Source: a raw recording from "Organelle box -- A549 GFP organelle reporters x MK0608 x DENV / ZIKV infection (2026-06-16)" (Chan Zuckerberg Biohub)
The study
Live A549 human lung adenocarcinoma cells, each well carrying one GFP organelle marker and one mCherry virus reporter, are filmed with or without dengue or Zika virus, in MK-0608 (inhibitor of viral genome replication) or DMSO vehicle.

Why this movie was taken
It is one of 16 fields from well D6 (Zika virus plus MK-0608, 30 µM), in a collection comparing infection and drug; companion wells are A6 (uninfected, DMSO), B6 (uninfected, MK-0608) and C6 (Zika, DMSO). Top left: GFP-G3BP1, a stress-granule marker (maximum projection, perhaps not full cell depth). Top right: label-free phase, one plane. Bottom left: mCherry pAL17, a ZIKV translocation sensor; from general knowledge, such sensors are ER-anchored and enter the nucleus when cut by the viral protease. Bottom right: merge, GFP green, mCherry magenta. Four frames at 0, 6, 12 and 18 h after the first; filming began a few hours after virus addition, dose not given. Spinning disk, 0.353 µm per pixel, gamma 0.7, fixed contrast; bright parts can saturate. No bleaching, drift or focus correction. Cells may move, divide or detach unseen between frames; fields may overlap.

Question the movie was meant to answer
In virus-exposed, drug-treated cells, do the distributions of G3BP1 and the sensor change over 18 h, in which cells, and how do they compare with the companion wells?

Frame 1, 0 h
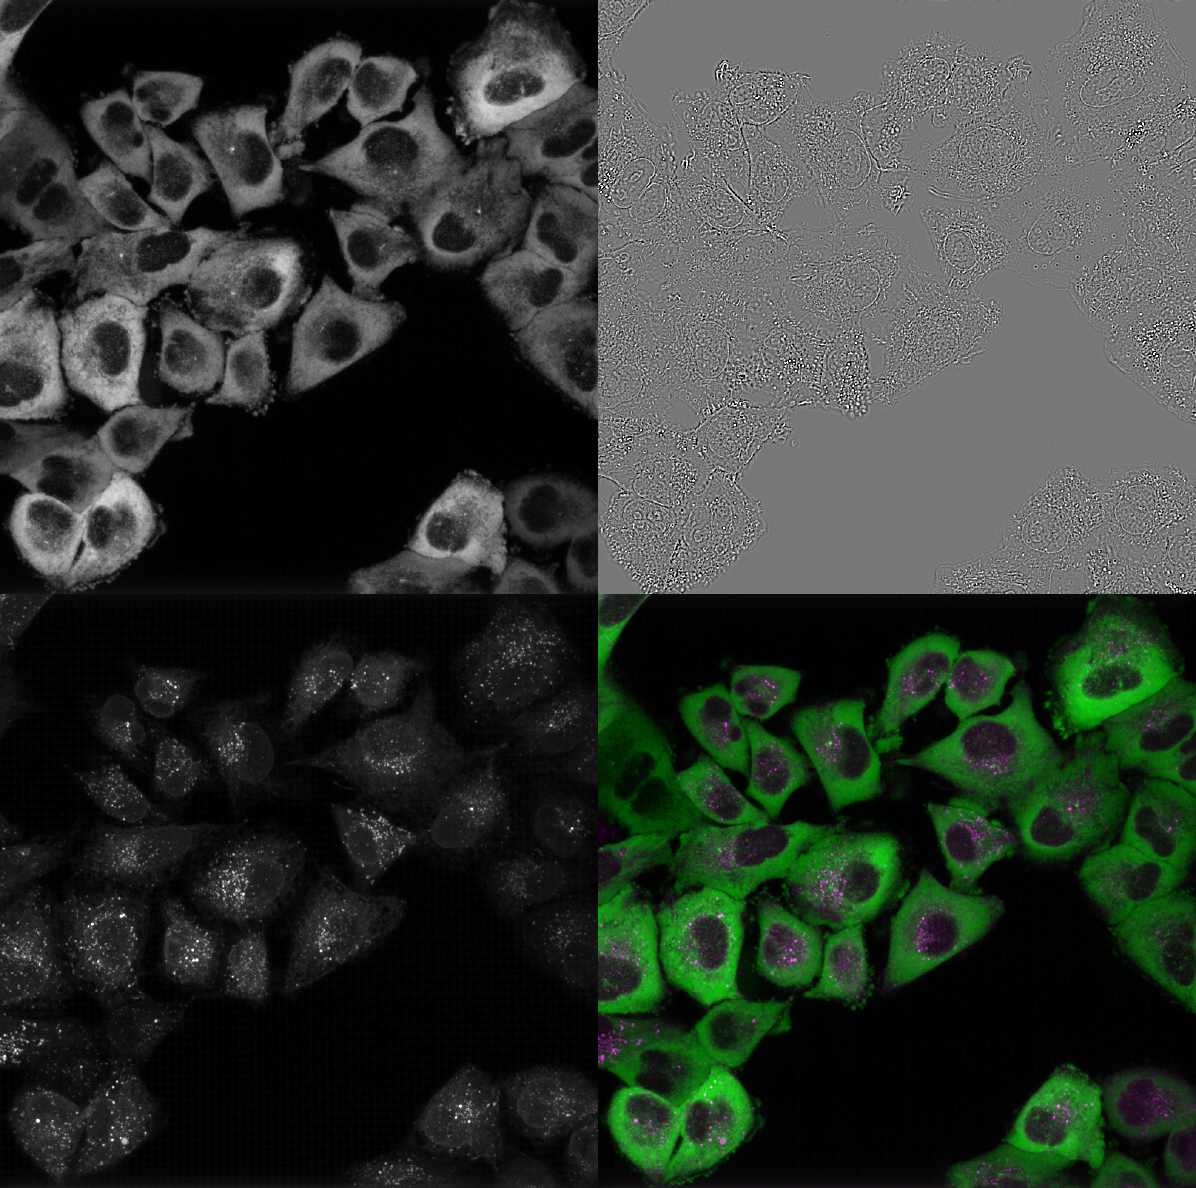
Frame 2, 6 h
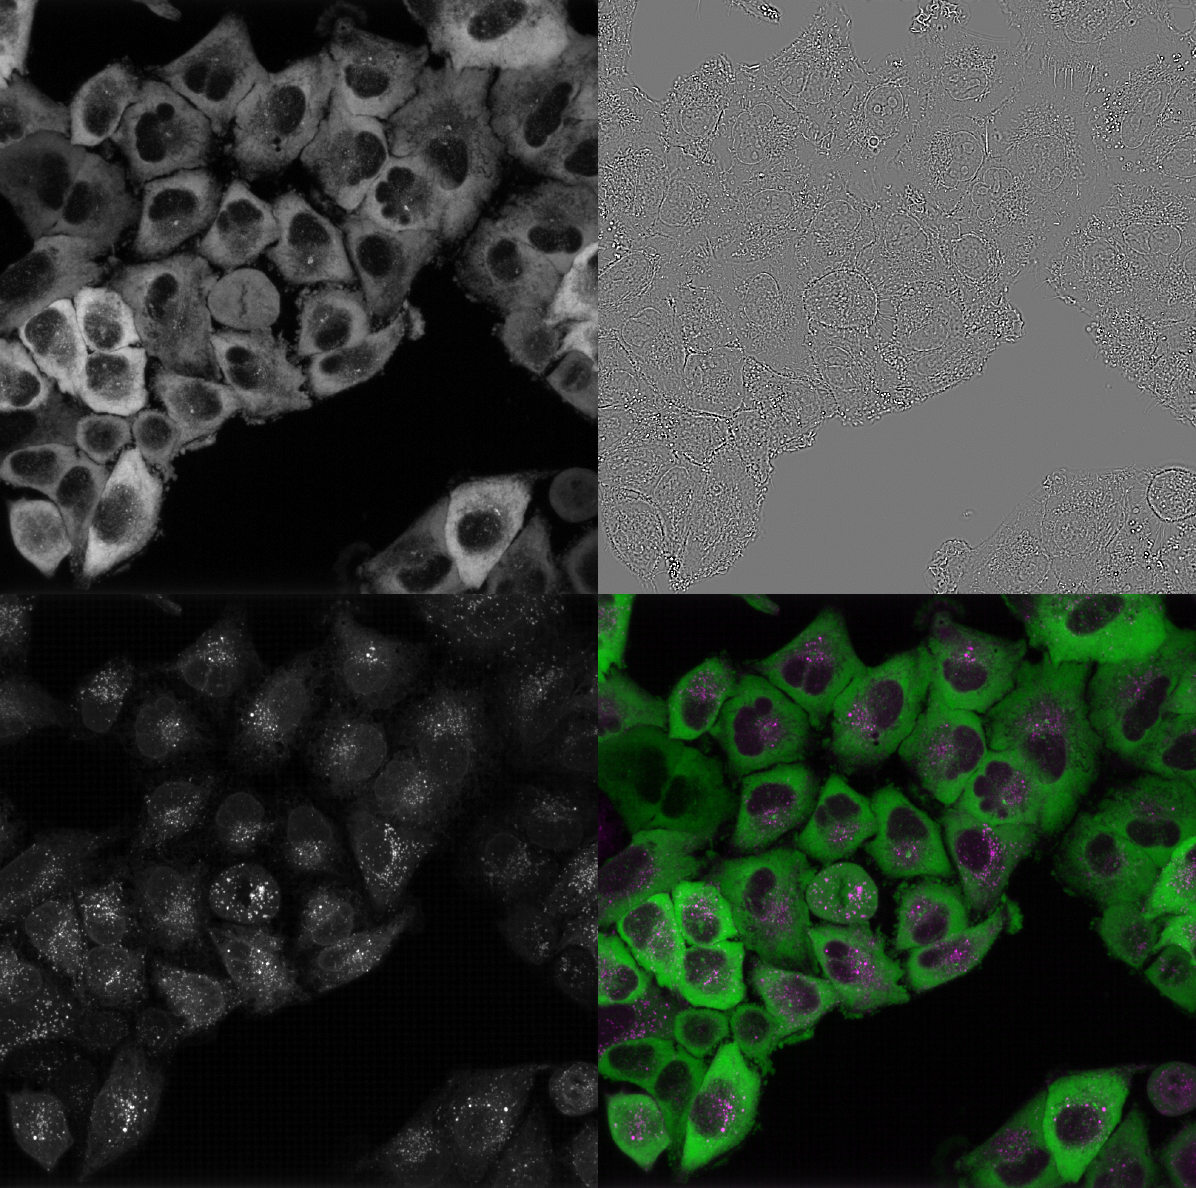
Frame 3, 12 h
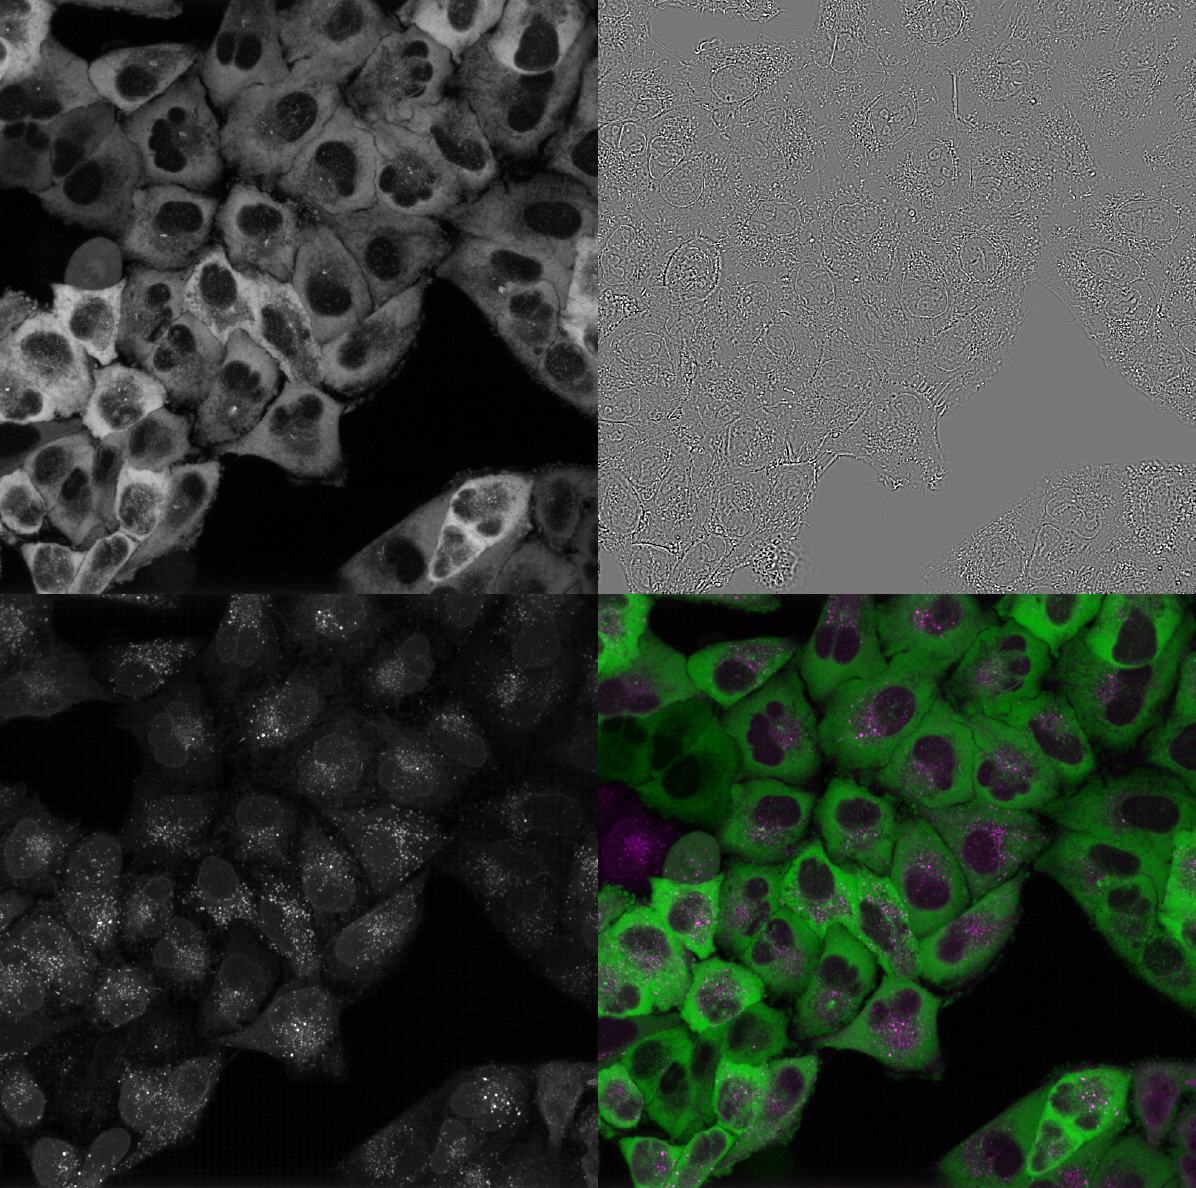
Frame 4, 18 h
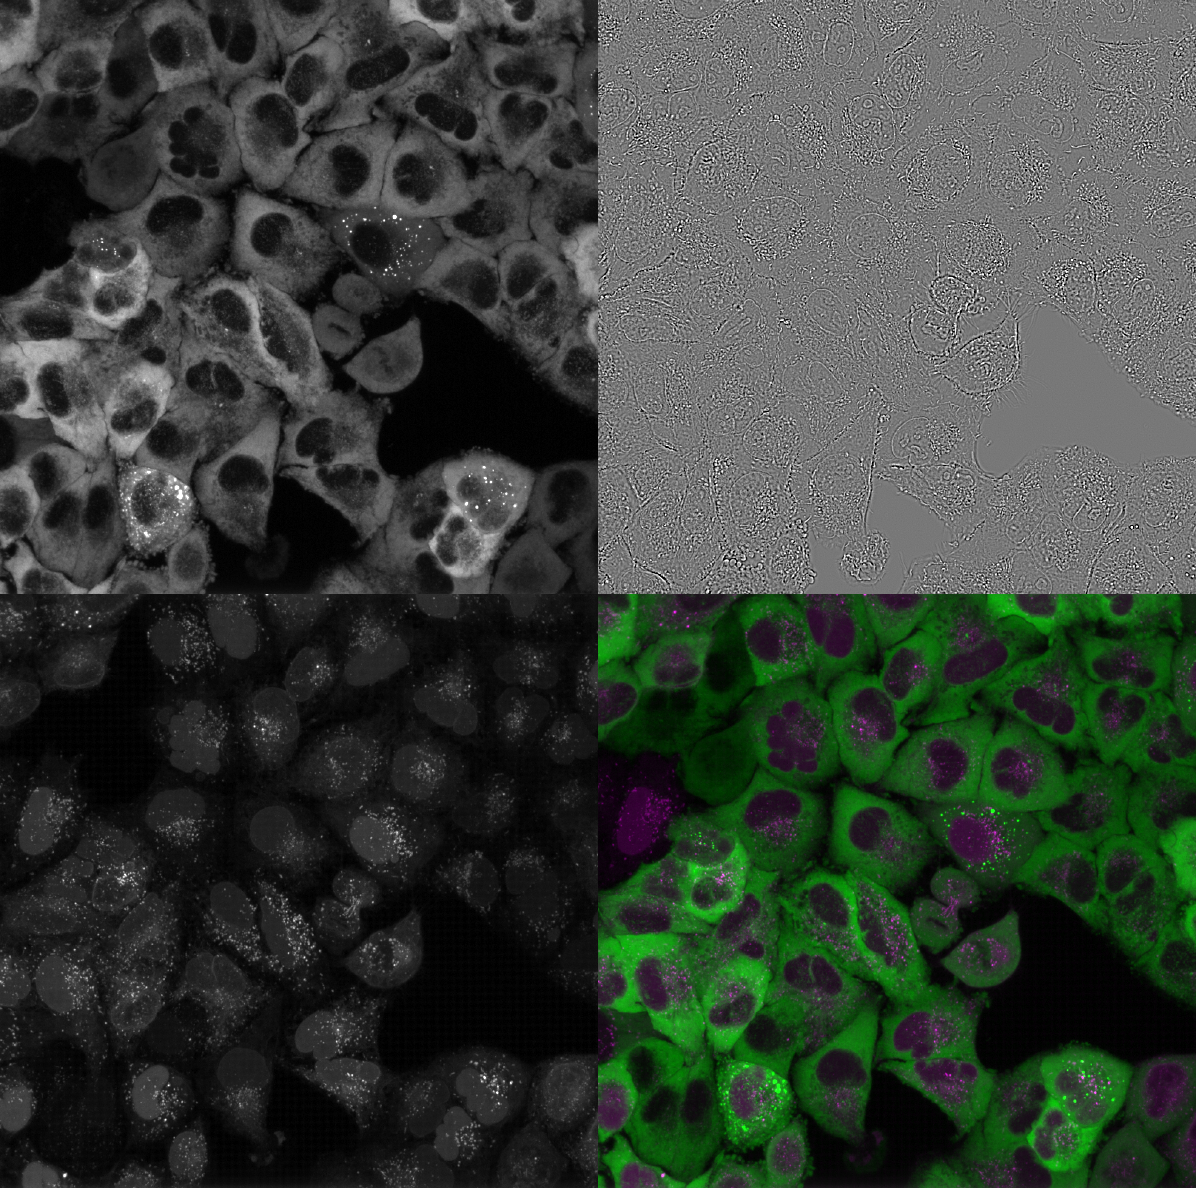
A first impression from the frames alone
One cell appears to show nuclear sensor and low cytosolic G3BP1 before its foci appear. At 12 h the probable same cell has diffuse, somewhat low G3BP1 without a field of foci, yet its nucleus already looks more strongly sensor-labelled than most neighbours. At 18 h its cytosol is dimmer still, it is full of compact foci, and its nucleus is among the most filled. This suggests an order within a single cell: protease activity first, G3BP1 condensation later. It goes further than the count of filled nuclei without foci. The low cytosolic pool could reflect recruitment into foci, reduced reporter synthesis after translation arrest, or low expression from the start.

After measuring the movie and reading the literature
Sensor and G3BP1 change together; order unproven
In one drug-treated, Zika-exposed cell the virus sensor clearly filled the nucleus and G3BP1 formed dots within the same unfilmed six hours, so the films do not show which came first, and another cell formed such dots and lost them again without its nuclei filling.

The order of events is not established. It needs frames minutes apart; these are 6 h apart.

What is seen is one cell. At 18 h it has a field of compact G3BP1 foci, a dim cytosol and a sensor-filled nucleus. A puncta-rich cell with one oval nucleus keeps its place under the same two neighbours from 0 h, so the identity is probable.

The claim turns on 12 h. The nucleus is brighter than most (rank 6 of 28), but cytosolic sensor ranks 3 of 28 and the nuclear-to-cytosolic ratio only 16 of 28. A puncta-resistant ratio runs 1.92, 1.70, 1.68, then 3.27; the 12 h value is mid-range for the uninfected, drug-treated well. So the reader probably took high sensor content for nuclear entry. Against this, nuclear signal rose by a third from 6 to 12 h and the nuclear rim faded, within the control range. A weak early leak remains possible.

Low G3BP1 is confirmed but does not mark foci onset: it fell from 233 at 0 h to 145 at 12 h while the cell spread, then to 112. Foci hold about 14% of GFP, and total GFP did not fall in rough outlines, so loss of reporter synthesis is not needed.

Does an earlier nuclear ratio predict foci? In hand-matched cells with usable masks it exceeded the control's 90th percentile in 1 of 4 later-foci and 5 of 19 foci-free drug-treated cells, and in 6 of 9 and 8 of 12 vehicle cells. It did not. Absolute nuclear brightness did differ in the drug well (p=0.01, four cells), not in vehicle (p=0.32); expression or thickness may explain it.

One cell in D6_6 runs the other way. It shows foci at 6 h with unfilled nuclei; probably the same cell has none at 12 h, and its nuclei still look unfilled at 18 h. Foci can therefore appear and vanish without detectable entry. Conversely, 14 of 18 measured foci-free drug-treated cells exceed the control's 90th percentile at 18 h, so filling without foci is common.

The mechanism is untested. Parental A549 typically form RNase L-dependent G3BP1 bodies after dsRNA, so 'stress granule' and 'translation arrest' go beyond the data. Maximum projection could create the modest 12 h brightness, not the 18 h foci.

The record reports no result. Nearest is the dengue protease reporter PMC9640912, without G3BP1. The relative timing was not found in print and remains unresolved here. Deciding test: sensor and G3BP1 at 10-15 min intervals, with a second marker such as PABPC1.

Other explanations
1. Protease first, foci later in this cell (the reader's). For: slight nuclear rise and rim loss by 12 h; higher absolute nuclear sensor before foci in D6; at 12 h in D6_9 about 24% of cells pass ratio 2 while no clear foci-filled cell is visible, against 0% in B6_1; one later-foci D6_9 cell near (150,385) looks filled at 12 h, mask unusable. Against: target ratio not raised. About 25%. A more sensitive reporter would give the same order.
2. Foci do not depend on detectable nuclear entry, or come first. For: 1 binucleate D6_6 cell has a ring of foci at 6 h with unfilled nuclei (ratio 1.78, below the B6_1 90th percentile of 2.13), probably the same cell has none at 12 h and its nuclei still look unfilled at 18 h. Against generality: one cell, possibly uninfected and stressed. It shows foci can vanish between frames, so an unseen earlier episode in the target is possible.
3. Identity mismatch. For: 6 h gap, moving and dividing neighbours. Against: four-frame continuity and nuclear size. About 10%.
4. RNase L-dependent bodies, not classic stress granules. For: small, round, and parental A549 make these after dsRNA. Not separable with G3BP1 alone.
5. Imaging. Maximum projection can superpose cytosolic puncta on nuclei and alter apparent depth as a cell spreads, so it could produce the modest 12 h brightness and part of the G3BP1 dimming. It is unlikely to make the 18 h foci or uniform nuclear filling. Six-hour sampling is what makes an apparent order. Saturation is minor.
(Percentages for 1 and 3 overlap and are judgements.)

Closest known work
Nearest, PMC9640912 (passages opened): live ER-anchored, protease-released nuclear reporter in dengue infection, entry from about 8 h, followed in single cells against ER signal. Same sensor principle; no G3BP1, other virus.
PMC6613768 (passages opened): about 10% of Zika-infected Huh7 cells have stress-granule foci at 24 h; fixed, no order.
PMC10830107 (passages opened): Zika and G3BP1 in A549; granules at 24 h in RNase L-knockout cells; says parental A549 make only RNase L bodies after dsRNA; fixed.
PMC7008361 (passages opened): live GFP-G3BP1 imaging of small round RNase L bodies; trigger poly(I:C).
PMC8177694 (passages opened): dengue often activates RNase L in A549; no live order.
PMC8857493 (abstract only): flavivirus-driven stress-granule disassembly.
Left as new: relative timing of protease-sensor entry and G3BP1 foci in the same Zika-infected cell. No paper found on it, and this movie does not resolve it.

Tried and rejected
Automatic nuclear segmentation missed the target and some foci cells and caught gaps, so seeded local segmentation was used; lobed or foci-filled nuclei still segmented poorly. One script failed after its first frame and one returned nothing; both were redone. Threshold counts carry a background of about 4-20 per cell. The first prediction test included tiny fallback masks; a check drops them and the ratio result stands. B6_1 is not wholly free of threshold hits: 1 cell passed 25 counts at 6 h, none at 18 h. C6_11 already had 28% of cells above ratio 2 at 0 h, so its early ratios are weak evidence. Folders present in the sandbox that I had not opened were not used.

